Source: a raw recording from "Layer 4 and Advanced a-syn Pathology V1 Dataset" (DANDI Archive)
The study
Alpha-synuclein preformed fibrils, which seed Lewy-like aggregates, were injected into mouse primary visual cortex (V1). Neuronal calcium was then imaged in vivo, in layer 4 at 3-6 months and in other mice at a later stage of pathology.

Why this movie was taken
It is one of many runs collected to follow V1 activity after injection. Live Scnn1a-Cre:GCaMP8s mouse 1845, 4 months after injection; the file does not say whether it received fibrils or was a control. The run is labelled DG, read as drifting gratings; stimulus times are not stored. Two-photon imaging of GCaMP8s, mainly in layer 4 excitatory neurons, brighter when they fire; aggregates are not labelled. Left: fluorescence. Right: rise above baseline (dF/F against each pixel's 30th percentile in this clip), black 0% to white +98%; fine speckle is noise and embossed edges are tissue motion. The clip is raw frames 634-1233 of 1500, recorded at 10 Hz, 4 averaged per frame (0.4 s), 150 frames, 0-59.6 s of clip time. Frames were rigidly aligned, smoothed and downsized; fixed contrast; bleaching uncorrected. No spatial scale; orientation may be rotated or mirrored.

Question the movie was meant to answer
Which cells in this field change in calcium signal during the visual stimulation run, when, and are the changes shared or separate?

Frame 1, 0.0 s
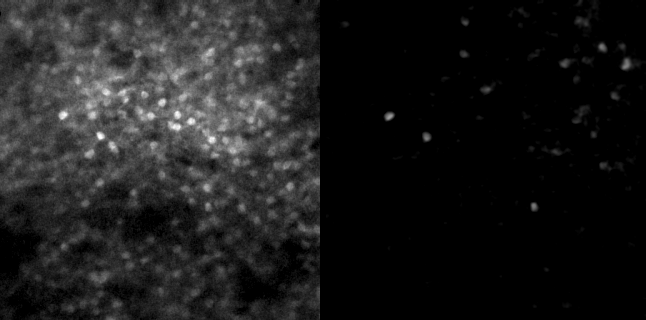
These are layer 4 excitatory neurons of mouse primary visual cortex, the main cortical targets of thalamic visual input, packed as small round somata among a hazy mesh of dendrites and axons. When a neuron fires, calcium enters through voltage-gated channels and binds GCaMP8s, which brightens quickly and fades over several hundred milliseconds as calcium is cleared. In healthy V1, many such cells prefer particular grating orientations and positions in visual space, so a drifting grating should recruit a subset, while arousal or running can shift many cells together. The run probes whether this recruitment is sparse or shared four months after injection; whether this mouse carries seeded alpha-synuclein is unknown.

The clip opens mid-run with the network already sparsely active. Two well-separated somata on one flank and one deeper in the field stand clearly above their own baselines, and a looser group of cells on the opposite flank is moderately raised, with fainter patches that may be neuropil or slight motion. Most somata that are bright in raw fluorescence, including the central cluster, show little rise, so their brightness probably reflects indicator level, focus or steady calcium. Without stimulus times, none of these responses can yet be called visually driven.

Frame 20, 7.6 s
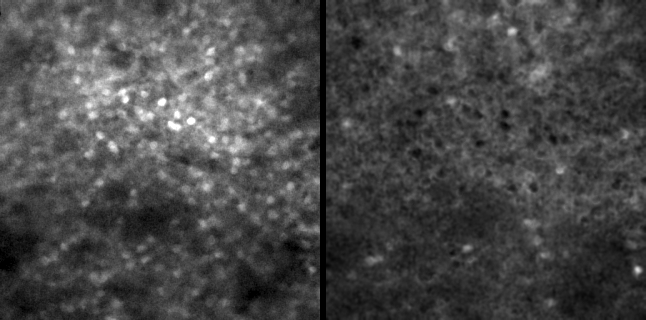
The layer 4 network alternates between quiet spells and shared rises, with different mixes of cells on top. Of the opening flank pair, one fades over about 3 s while the other stays raised until about 4.8 s. A modest group is active at 1.2 s and looks nearly silent at 2.4 s, yet several of these flank cells remain 30-45% above their surroundings, so it is mainly the common signal that dips. From 3.2 to 5.2 s scattered somata rise together, including one in the central cluster that plateaus from 4.4 to 5.2 s, has lost more than half its rise by 6.4 s and is nearly gone by 7.2 s. A cell at the far edge climbs from 3.2 s, peaks at 6.4 s and is still strong at 7.6 s, so timing is only partly shared.

At 7.6 s the field brightens by about a quarter in one 0.4 s step, mostly in neuropil, the dendrites and axons between somata. Several bright somata appear as dark holes, so they gain proportionally less than their surroundings. Widespread synaptic input without matching somatic firing is one explanation, and arousal could drive it. The brain is no more displaced then than in the quiet moments around 2 s, so sideways motion alone does not make the haze; a small focus or light change could still contribute.

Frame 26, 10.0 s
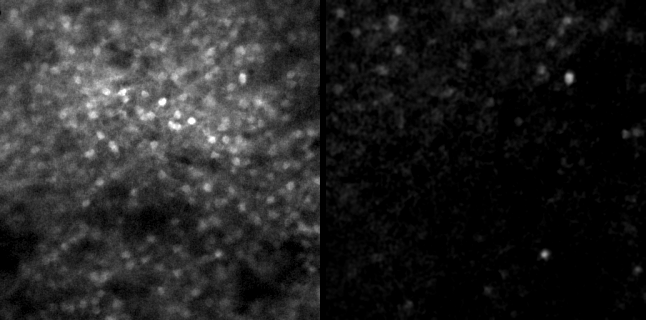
Individual layer 4 neurons now fire in their own time windows while the background subsides, which is the clearest evidence so far of separate signals. A cell in the central cluster rises modestly at 8.0 s and fades over about a second, while its immediate neighbours stay dark, so closeness does not mean shared firing. An isolated cell deeper in the field climbs from 8.0 s, stays strong through 9.6 s and is fading at 10.0 s. A flank cell starts later, surges by 9.2 s, brightening in raw fluorescence too, and remains raised. On the opposite flank an edge neuron stays some 40% above its surroundings from 7.6 to 9.6 s, with two weaker companions near it. Staggered onsets like these could reflect different grating preferences or ongoing activity; without stimulus times the two cannot be told apart.

The diffuse neuropil signal falls after 7.6 s, returns at 9.2 s and drops sharply by 9.6 s, faster than these somata fade. That does not rule out synaptic calcium: jGCaMP8s has half-decayed in about 0.2 s in fly neurons [PMC10060165], so brief input could end within one step, while the somata probably keep firing. A light or focus change remains possible. By 10.0 s most of the population is near baseline.

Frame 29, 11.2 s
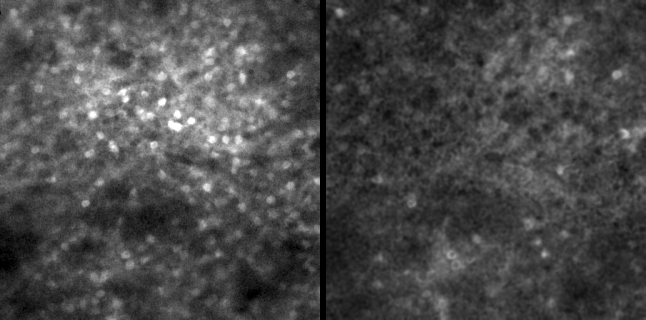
The layer 4 network finishes one set of separate somatic responses, then enters another field-wide rise within a single 0.4 s step. The flank cell that surged at 9.2 s dims steadily through 10.8 s, and the isolated deeper cell also fades, consistent with firing slowing or stopping and calcium being pumped out. As they decline, a cell nearer the edge emerges at 10.8 s and is stronger at 11.2 s, while one of a neighbouring edge pair, raised since 7.6 s, brightens again, so these cells still keep different timing.

At 11.2 s neuropil brightens almost everywhere by about a third, again leaving many somata as darker holes. Cell outlines appear as rings deeper in the field, and curved, vessel-like edges emerge. The brain is not displaced and its fine structure stays as it was, so motion is not needed to explain the haze, although a slight focus change cannot be excluded. Shared synaptic and axonal calcium is a plausible source: in layer 2/3 of V1, neuropil signals are coherent over at least 200 micrometres [PMC5519560]. The rings fit GCaMP in cytoplasm around a dim nucleus, but do not by themselves show firing.

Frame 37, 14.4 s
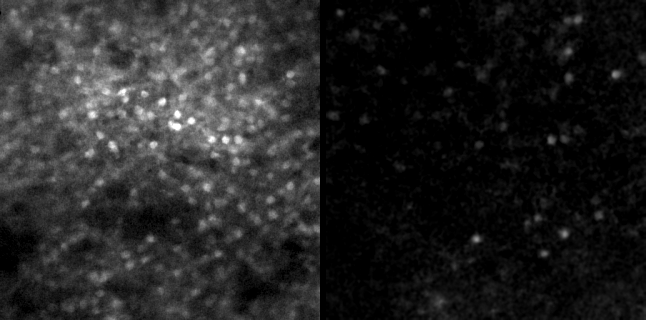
As the field-wide rise drains away, individual layer 4 neurons emerge with staggered firing. The haze falls by 11.6 s, returns at 12.0 s, lingers, and is almost gone at 14.4 s. The vessel-like edges fade with it, but one of the deep ring-shaped somata stays about 20-30% above its surroundings until 12.4 s and is still raised at 14.0 s, which favours calcium inside that cell over a passing optical change. Compact somata remain visible after the background darkens, so their rises are better evidence of spiking.

The isolated deep cell of 8.0-10.0 s is strong again from 12.4 to 13.2 s, then fades. The flank cell that emerged at 10.8 s peaks near 13.2 s and stays raised at 14.4 s. In the row of three bright somata, the outer cell rises at 12.8 s, its middle neighbour is strong at 14.0 s, and the outer one brightens again relative to its surroundings at 14.4 s as the middle one dims. Adjacent neurons therefore keep separate timing, probably reflecting different inputs or tuning. The edge-pair cell that brightened at 11.2 s has faded by 13.2 s; its crescent shape suggests part of that signal was motion.

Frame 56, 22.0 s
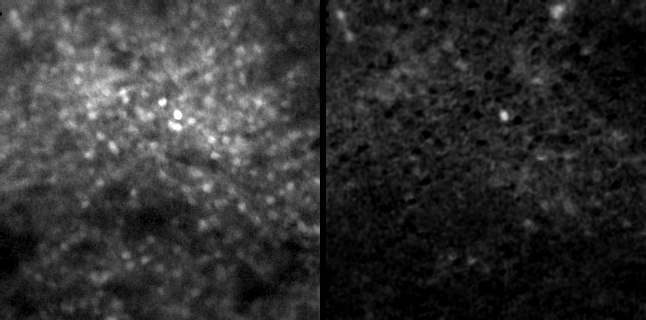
Two touching layer 4 neurons in the central cluster hand activity from one to the other. One is strong at 16.8 s. At 18.4 and 19.6 s both are moderately raised, then the first fades at 20.8 s while its partner brightens and dominates at 22.0 s. Another immediate neighbour becomes a dark hole. The pair's overlap could reflect shared input with different tuning or spontaneous timing, but some optical spill between them is possible.

Deeper in the field, one cell is raised from 14.4 to 16.8 s and weakens by 18.4 s, while several others take brief turns. Two patches at opposite ends of the far edge are longer lasting or late-rising.

By 22.0 s many somata fall to baseline or below within a mottled neuropil, and their raw outlines soften, so a focus shift probably explains much of this apparent silence. The active cluster cell brightens despite that loss, which makes real firing its likeliest cause.

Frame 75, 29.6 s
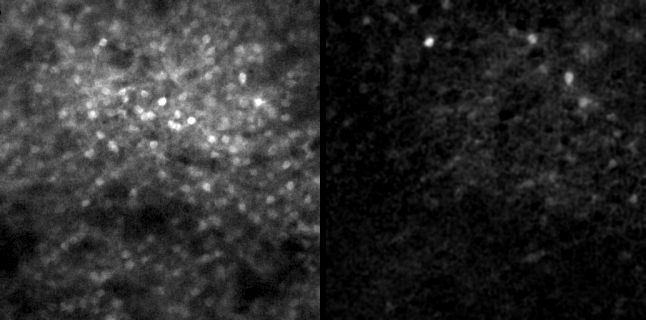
Layer 4 activity moves from the central cluster to flank neurons, many of which were active together earlier. The cluster cell that dominated at 22.0 s fades by 23.2 s. At 22.8 s a set of scattered neurons rises in one step, and its membership resembles the set of 3-5.6 s: about a third of those cells return, three times the rate among other cells, including the adjacent cluster cell that peaked at 4.4-5.2 s and takes a turn again at 24.4 s. A repeated grating, a returning behavioural state, or partly a return to the same focal depth could bring them back. By 29.6 s the cluster cell of 22.0 s has dimmed below its own baseline, consistent with its firing having stopped. The neighbour that was a dark hole at 22.0 s is bright again but near baseline, so that hole is not a sign of inhibition.

The brightest flank neuron of the set is high from 22.8 to 25.2 s and then declines. At 25.6 s a patch of somata and neuropil brightens together, hinting at shared local input, though embossed edges make motion an alternative. An elongated cell there, the one that surged at 9.2 s, remains raised through 29.6 s. Across the field a neuron is active from 25.6 to 29.6 s, joined from 27.2 s by two edge companions. These outlast swings in the background, so repeated firing probably sustains their calcium; tuning remains unknown.

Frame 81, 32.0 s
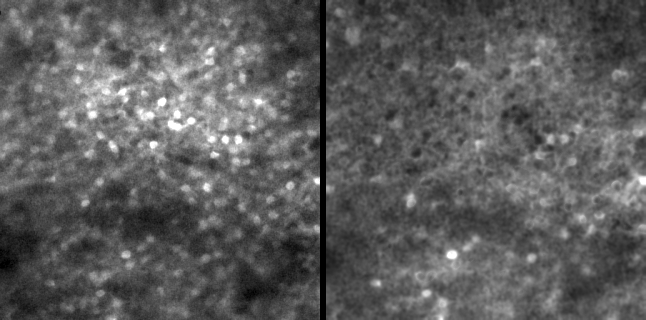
The layer 4 network goes from a fading, sparse state through a field-wide trough into its broadest rise so far. The isolated flank neuron and the elongated cell dim over about a second after 29.6 s, consistent with firing slowing and calcium being cleared. At 30.8 and 31.2 s almost all somata and neuropil drop below baseline together, by roughly 10% in bright and dim tissue alike. The fine structure of the tissue is unchanged, so focus loss is unlikely; a lull in shared input, a blood-volume change or less light could do it. Since the baseline is each point's 30th percentile, such dips are the low phase of a continuing fluctuation rather than abnormal silence.

Neuropil then rebounds at 31.6 s and strengthens by 32.0 s, when the field is about a third above its mean, leaving central somata as dark holes. The brain is not displaced sideways, but rings and changed cell outlines suggest that a modest focus change accompanies possible arousal. On top of this, a deep neuron and an edge cell brighten sharply within the last 0.4 s, and two adjacent cells in the row of three rise together. The compact deep soma is the best candidate for real firing, though a focal shift could also bring it into view; whether its signal outlasts the haze will help decide.

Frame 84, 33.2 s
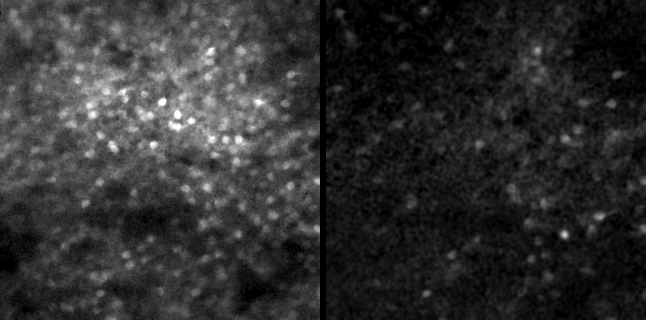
The layer 4 network drops out of its broad rise within about a second, leaving activity in individual neurons. Neuropil stays high at 32.4 s, falls by 32.8 s and is close to baseline at 33.2 s. Rings and dark central holes fade with it, fitting the end of an arousal or movement episode, perhaps with a focus change.

The deep neuron peaks at 32.4 s, after the haze, and falls smoothly through 32.8 s to a faint signal at 33.2 s. Brief firing followed by calcium clearance fits this best. The edge cell, near the border, dims with the haze, so its firing is less certain.

Two flank neurons behave differently. One compact soma, already modestly raised, brightens by 33.2 s as its surroundings darken, making renewed firing likely. Its neighbour stays raised, with a thin process, probably a dendrite, now visible. Both were also raised together at 13.2-13.6 s, and more than half of the cells active at 12.0-14.4 s are active again between 32.0 and 34.0 s, against about a quarter of the others, so this set too has returned. A repeated stimulus or state is possible. Another cell emerges on the opposite side of the central cluster from this pair, within a faintly raised patch; it is the bright flank neuron of 22.8-25.2 s.

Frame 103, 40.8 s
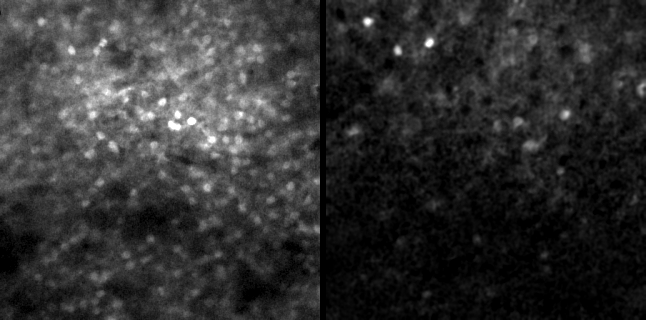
Two touching neurons in the central cluster now fire together, the clearest shared somatic response so far, and they are the same two that handed activity over between 16.8 and 22.0 s. Both stand out faintly during a field-wide trough at 34.4 s. One reaches the top of the dF/F range at 35.2 s and the other by 35.6 s; the leader also weakens first, by 37.2 s, and both are nearly gone by 39.6 s. They form two compact bodies while adjacent cells stay near baseline or dark, so common synaptic drive or mutual excitation is likelier than a focus change, though some optical spill remains possible. The same pair can therefore share a burst or take turns, so their inputs overlap only in part.

Three neurons nearer the edge surge at 35.2-35.6 s, alongside a modest neuropil rise, and two remain prominent at 36.8 s. All three were active at 4-5 s, and two of them again at about 24 s, so part of that set is back for a third time. The flank pair from 33.2 s has largely faded.

After near silence at 39.6 s, a trio along the opposite edge starts at 40.0 s and is fully lit at 40.4 s; it includes the three neurons that were raised together at 27-29 s. A third cluster cell rises modestly while the pair stays quiet. Such returning, switching sets fit visually driven or spontaneous ensembles, but stimulus times are needed to choose.

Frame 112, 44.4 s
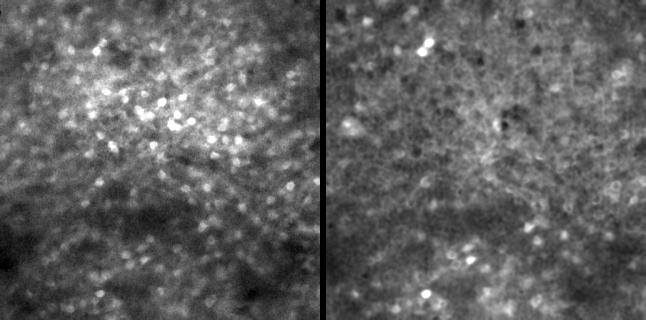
A trio of edge neurons sustains a shared response while the rest of layer 4 goes quiet around it. All three stay bright through the trough at 42.0 s. One weakens by 42.4 to 43.2 s while the other two persist to 43.2 s and dim by 44.0 s. Activity outlasting a loss of background argues for real, repeated firing and common drive, followed by separate endings. This bout is stronger in all three than their shared rise at 27-29 s, so common drive to them has returned. The third cluster cell and its neighbours fade over the same period.

At 43.2 s two deep neurons emerge as the deeper neuropil rises while tissue toward the edge stays dark, suggesting local input or uneven focus. Two mid-field cells flare at 44.0 s. At 44.4 s they are harder to see in the haze, and stand out from their surroundings by about half to three-quarters as much as before, so brief firing is slowing in them or focus is changing.

By 44.4 s neuropil brightens field-wide again, with rings and paired bright-dark edges in the cluster pointing to some local motion. A neuron touching one trio member surges in raw fluorescence too; firing is plausible, but its persistence must be tested.

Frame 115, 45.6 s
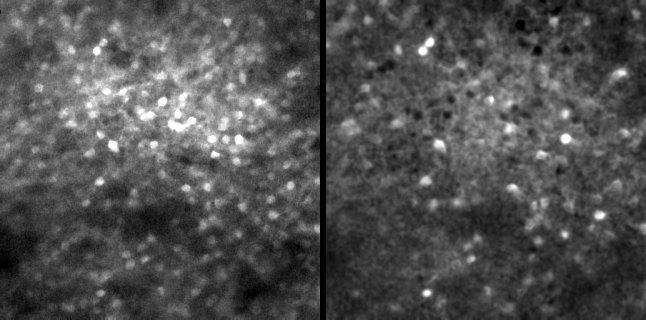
The layer 4 network starts to come down from its strongest field-wide rise with a set of individual neurons still active. Neuropil peaks around the central cluster at 44.8 s, after the deeper haze has begun to fade, and by 45.6 s is still at about two thirds of its peak. The touching edge pair stays bright throughout, so the surge seen at 44.4 s passes its persistence test and firing is now its likeliest cause. The compact deep neuron also outlasts the haze around it, and one of the mid-field cells that flared at 44.0 s grows again to a new peak at 45.6 s.

An end cell in the row of three ignites within 0.4 s at 44.8 s and stays near the top of the dF/F range, while its row neighbours rise no more than the tissue around them. That favours its own spiking over a shared focus change. A neuron just beside the row climbs more gradually through 45.6 s, and several flank cells appear by then. Their near-simultaneous rise could reflect shared visual or arousal drive, but crescent shapes, newly dark somata near the edge and a small displacement of the brain at 45.6 s suggest that motion contributes to some of it.

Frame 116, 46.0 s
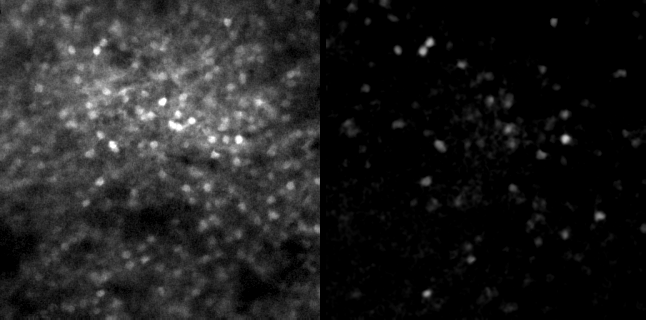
The broad layer 4 signal collapses within one 0.4 s step, uncovering a scattered set of neurons that keep their calcium raised. Neuropil falls from moderately raised to baseline or below almost everywhere, with only a weak residue around the central cluster. The touching edge pair, the end cell of the row, the neuron beside it, the deep neuron and several flank somata all remain. They dim together too, so part of their earlier brightness was probably haze or focus added to their own signal, with calcium clearance perhaps contributing.

Several flank cells that looked like crescents at 45.6 s are now compact, rounded bodies. This weakens the earlier suspicion that refocusing produced them and makes shared firing during the rise more likely. A patch near the far edge, by contrast, loses most of its signal, so motion or neuropil probably dominated there. The survivors are widely separated, fitting a distributed ensemble with common visual or arousal drive, still unassignable without stimulus times.

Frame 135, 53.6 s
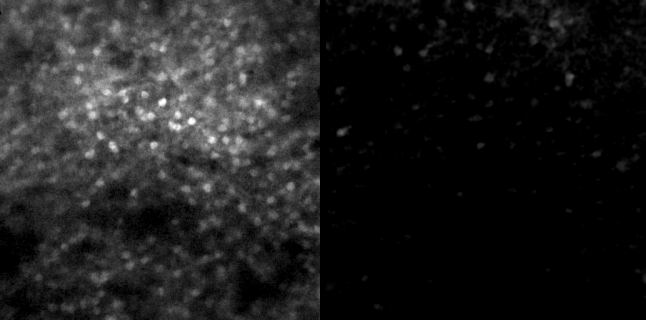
The layer 4 network passes activity to deeper neurons, then settles into its longest spell of weak somatic activity so far. The distributed ensemble of 46.0 s decays without renewal: the touching edge pair and the end cell of the row roughly halve by 47.2 s and are faint or lost by 48.4 s, fitting slowed firing and calcium clearance. Meanwhile a deep neuron already active at 43.2-45.6 s builds again from 47.2 s to a strong peak at 48.4 s, then fades as a nearby soma takes over at 49.2 to 49.6 s. This second local handover supports separate timing within local groups. A few edge cells also stay raised at 49.6 s.

The haze at 48.4 s has embossed texture, so motion contributes. At 51.6 s the whole field falls a quarter below its mean, the deepest trough so far, and the soma that took over at 49.2 s is almost the only one still visible, which makes sustained firing its likeliest cause. Another weak, even haze at 52.4 to 52.8 s recruits few somata, unlike the 44.4 s rise, so field-wide brightening need not mean population firing. By 53.6 s only neuropil near the far edge and a few dim somata remain raised; the deeper field is quiet.

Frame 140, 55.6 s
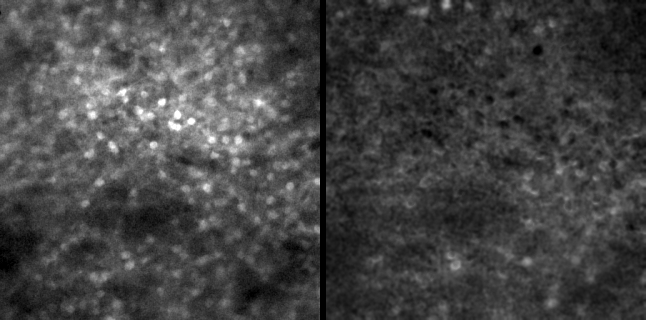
Layer 4 passes from its quiet spell into a small local response, then another abrupt field-wide rise. Only faint, even haze is present at 54.0 to 54.4 s. At 54.8 s a few closely spaced somata on the far edge brighten with the neuropil just around them, and they stay raised through 55.6 s while that surrounding haze fades. This outlasting favours local firing, perhaps from shared input, although realignment at the image border could contribute. A cell just inward of them is raised from 54.8 to 55.2 s, and two neighbouring flank neurons strengthen over the same period, the second within a patch of neuropil that brightens on their flank at 55.2 s.

By 55.6 s neuropil has brightened almost everywhere within 0.4 s, leaving many central somata as dark holes. The flank pair no longer stands out, and rings and embossed edges appear around deeper cells. The fine structure of the tissue is otherwise unchanged, so refocusing need not dominate; shared neuropil calcium, perhaps with arousal, is at least as likely. One deep ring-shaped cell is conspicuous. It is the neuron that took over firing at 49.2 s, so renewed activity is plausible, but must outlast the haze to be convincing.

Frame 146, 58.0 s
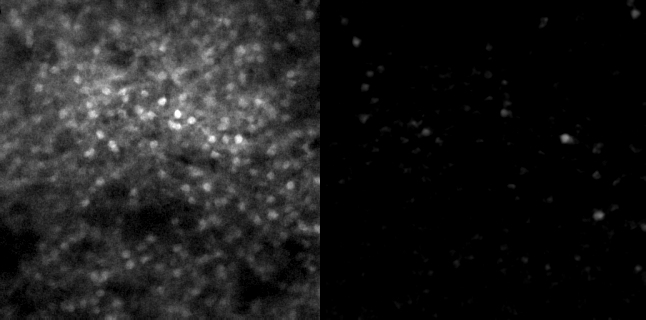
The layer 4 network runs through another broad rise and falls into a field-wide trough, with a few neurons still active. Neuropil peaks at 56.0 to 56.4 s, when two adjacent flank neurons and several deep ones brighten together. The flank pair is faint by 56.8 s, as the haze drops, but one deep neuron peaks at 56.4 s and fades over about a second, as clearing calcium would. The deep ring-shaped cell stands about 40% above its surroundings at 56.0 to 56.4 s and halves by 56.8 s with the haze, so its persistence test is inconclusive: brief firing or a focus change would both fit.

The end neuron in the row of three behaves differently. Already above its surroundings at 56.0 s, it emerges clearly at 57.2 s, peaks at 57.6 s in raw fluorescence too, and is dimmer but still prominent at 58.0 s, while its row neighbours stay near baseline. Rising as the background falls makes its own spiking likely. A deeper flank neuron also persists, and one on the opposite flank, raised since 56.4 s, is strongest at 56.8 s as the haze falls.

By 58.0 s nearly all neuropil is below baseline. As in earlier troughs, the tissue keeps its fine structure, so reduced shared input, a blood-volume change or less light are likelier than loss of focus; any of them may hide weaker responses.

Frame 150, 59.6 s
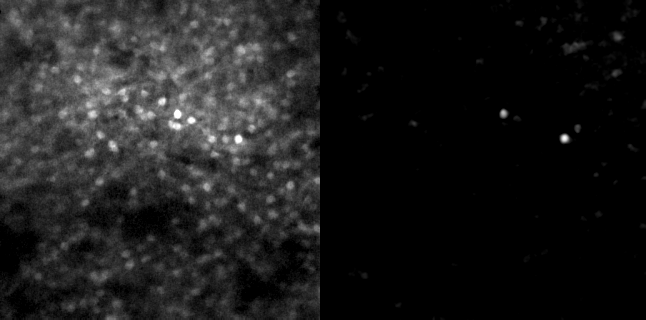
The layer 4 network ends the clip with three neurons that brighten together but keep separate timing afterwards, against a nearly silent background. The trough deepens at 58.4 s and almost hides the end cell of the row of three, though it stays above its surroundings. At 58.8 s neuropil rebounds, and the end cell jumps to the top of the dF/F range, probably through renewed firing. A small neuron just beside it surges in the same step, and one cell of the touching cluster pair brightens without its partner.

Haze falls at 59.2 s and is gone by 59.6 s. The end cell stays bright and the cluster cell peaks at 59.2 s, while the small neighbour is already fading, so calcium clearance after a brief burst could explain its loss. The two compact somata that outlast the haze are probably spiking. The deeper flank neuron seen at 58.0 s has nearly gone.

Across the clip, individual responses ride on shared fluctuations of uncertain origin, and partly overlapping sets of neurons return, at about 4, 24 and 36 s, at 8, 28 and 41 s, and at 13 and 32 s, each time in the same order. Repeated stimuli could produce this, as could a recurring behavioural state or brain position; visual drive remains untested without stimulus times.

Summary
Layer 4 excitatory neurons in V1 receive thalamic and local cortical input. When they spike, calcium enters and GCaMP8s brightens, then fades as calcium is cleared. In this clip a small, changing subset of neurons was active at most moments. Separated flank and deep cells opened it (0.0 s), a scattered set rose at 3-5.6 s, and staggered turns followed (8.0-14.4 s). Two touching cluster cells handed activity over between 16.8 and 22.0 s, and the same two fired together from 35.2 s. An edge trio was lit from 40.4 s, and a scattered ensemble remained at 46.0 s. After weak somatic activity around 52-54 s, the end cell of the row of three and one cell of the cluster pair were bright at 59.6 s. Sets of cells also returned: part of the 3-5.6 s set at 22.8-25 s and 35-37 s, and the trio that was raised at 27-29 s at 40-43 s.

Abrupt field-wide neuropil rises (for example 11.2, 32.0, 44.4 and 55.6 s) and troughs (31.2, 51.6 and 58.4 s) overlay this. Most occur without clear displacement or loss of fine structure, so shared neuropil calcium or a light or blood-volume change is likelier than motion alone; structure does change somewhat near 22.0, 32.0 and 44.8-45.6 s.

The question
This movie answers it partly. Signals change in flank, central-cluster, row-of-three, edge and deep neurons, each for about one to several seconds. Many changes are separate: row neighbours differ at 14.4 s, and the end cell is bright beside near-baseline row neighbours at 46.0 and 59.6 s. Others are shared by small groups: the cluster pair at 35.6 s, the edge trio at 40.4-43.2 s and the scattered set at 46.0 s, whose signals outlast the haze. Some sharing is repeated: activity patterns near 4, 8 and 13 s recur near 24, 28 and 32 s more closely than if each cell kept its own timing at random, and the first two recur again near 36 and 41 s. Field-wide changes are shared too, but their source is uncertain. Without stimulus times, no response can be assigned to the gratings; without the treatment group, none can be linked to alpha-synuclein.

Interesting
1. Sets of neurons return in the same order (about 4, 8 and 13 s, then 24, 28 and 32 s). A repeated grating sequence would do this, and so would a recurring behavioural state. Confidence that the sets recur is fairly high, but low as to cause, because brain position and weak background texture also partly recur. Aligning unmixed traces to grating direction across the whole run would test it. The touching cluster pair, which took turns at 16.8-22.0 s and fired together at 35.6 s, would show whether partly shared tuning explains both.

2. Neuropil and somatic signals can dissociate: the even haze at 52.4 s recruits few somata, whereas many stay active after the 44.4 s rise. Subthreshold or axonal input could produce this; in layer 2/3 of V1, neuropil signals are coherent over at least 200 micrometres [PMC5519560]. Confidence is low to moderate, since light and blood-volume changes are not excluded. A calcium-insensitive red reference, with pupil and running records, would separate these causes.

3. Several central neurons are bright in raw fluorescence yet often show little dF/F. High indicator expression, good focus or raised resting calcium could explain it; the last would matter if fibrils disturb calcium handling. I am sure of the pattern but not its cause. Calcium-independent excitation or lifetime imaging, plus later phospho-alpha-synuclein staining in fibril and control mice, would discriminate.

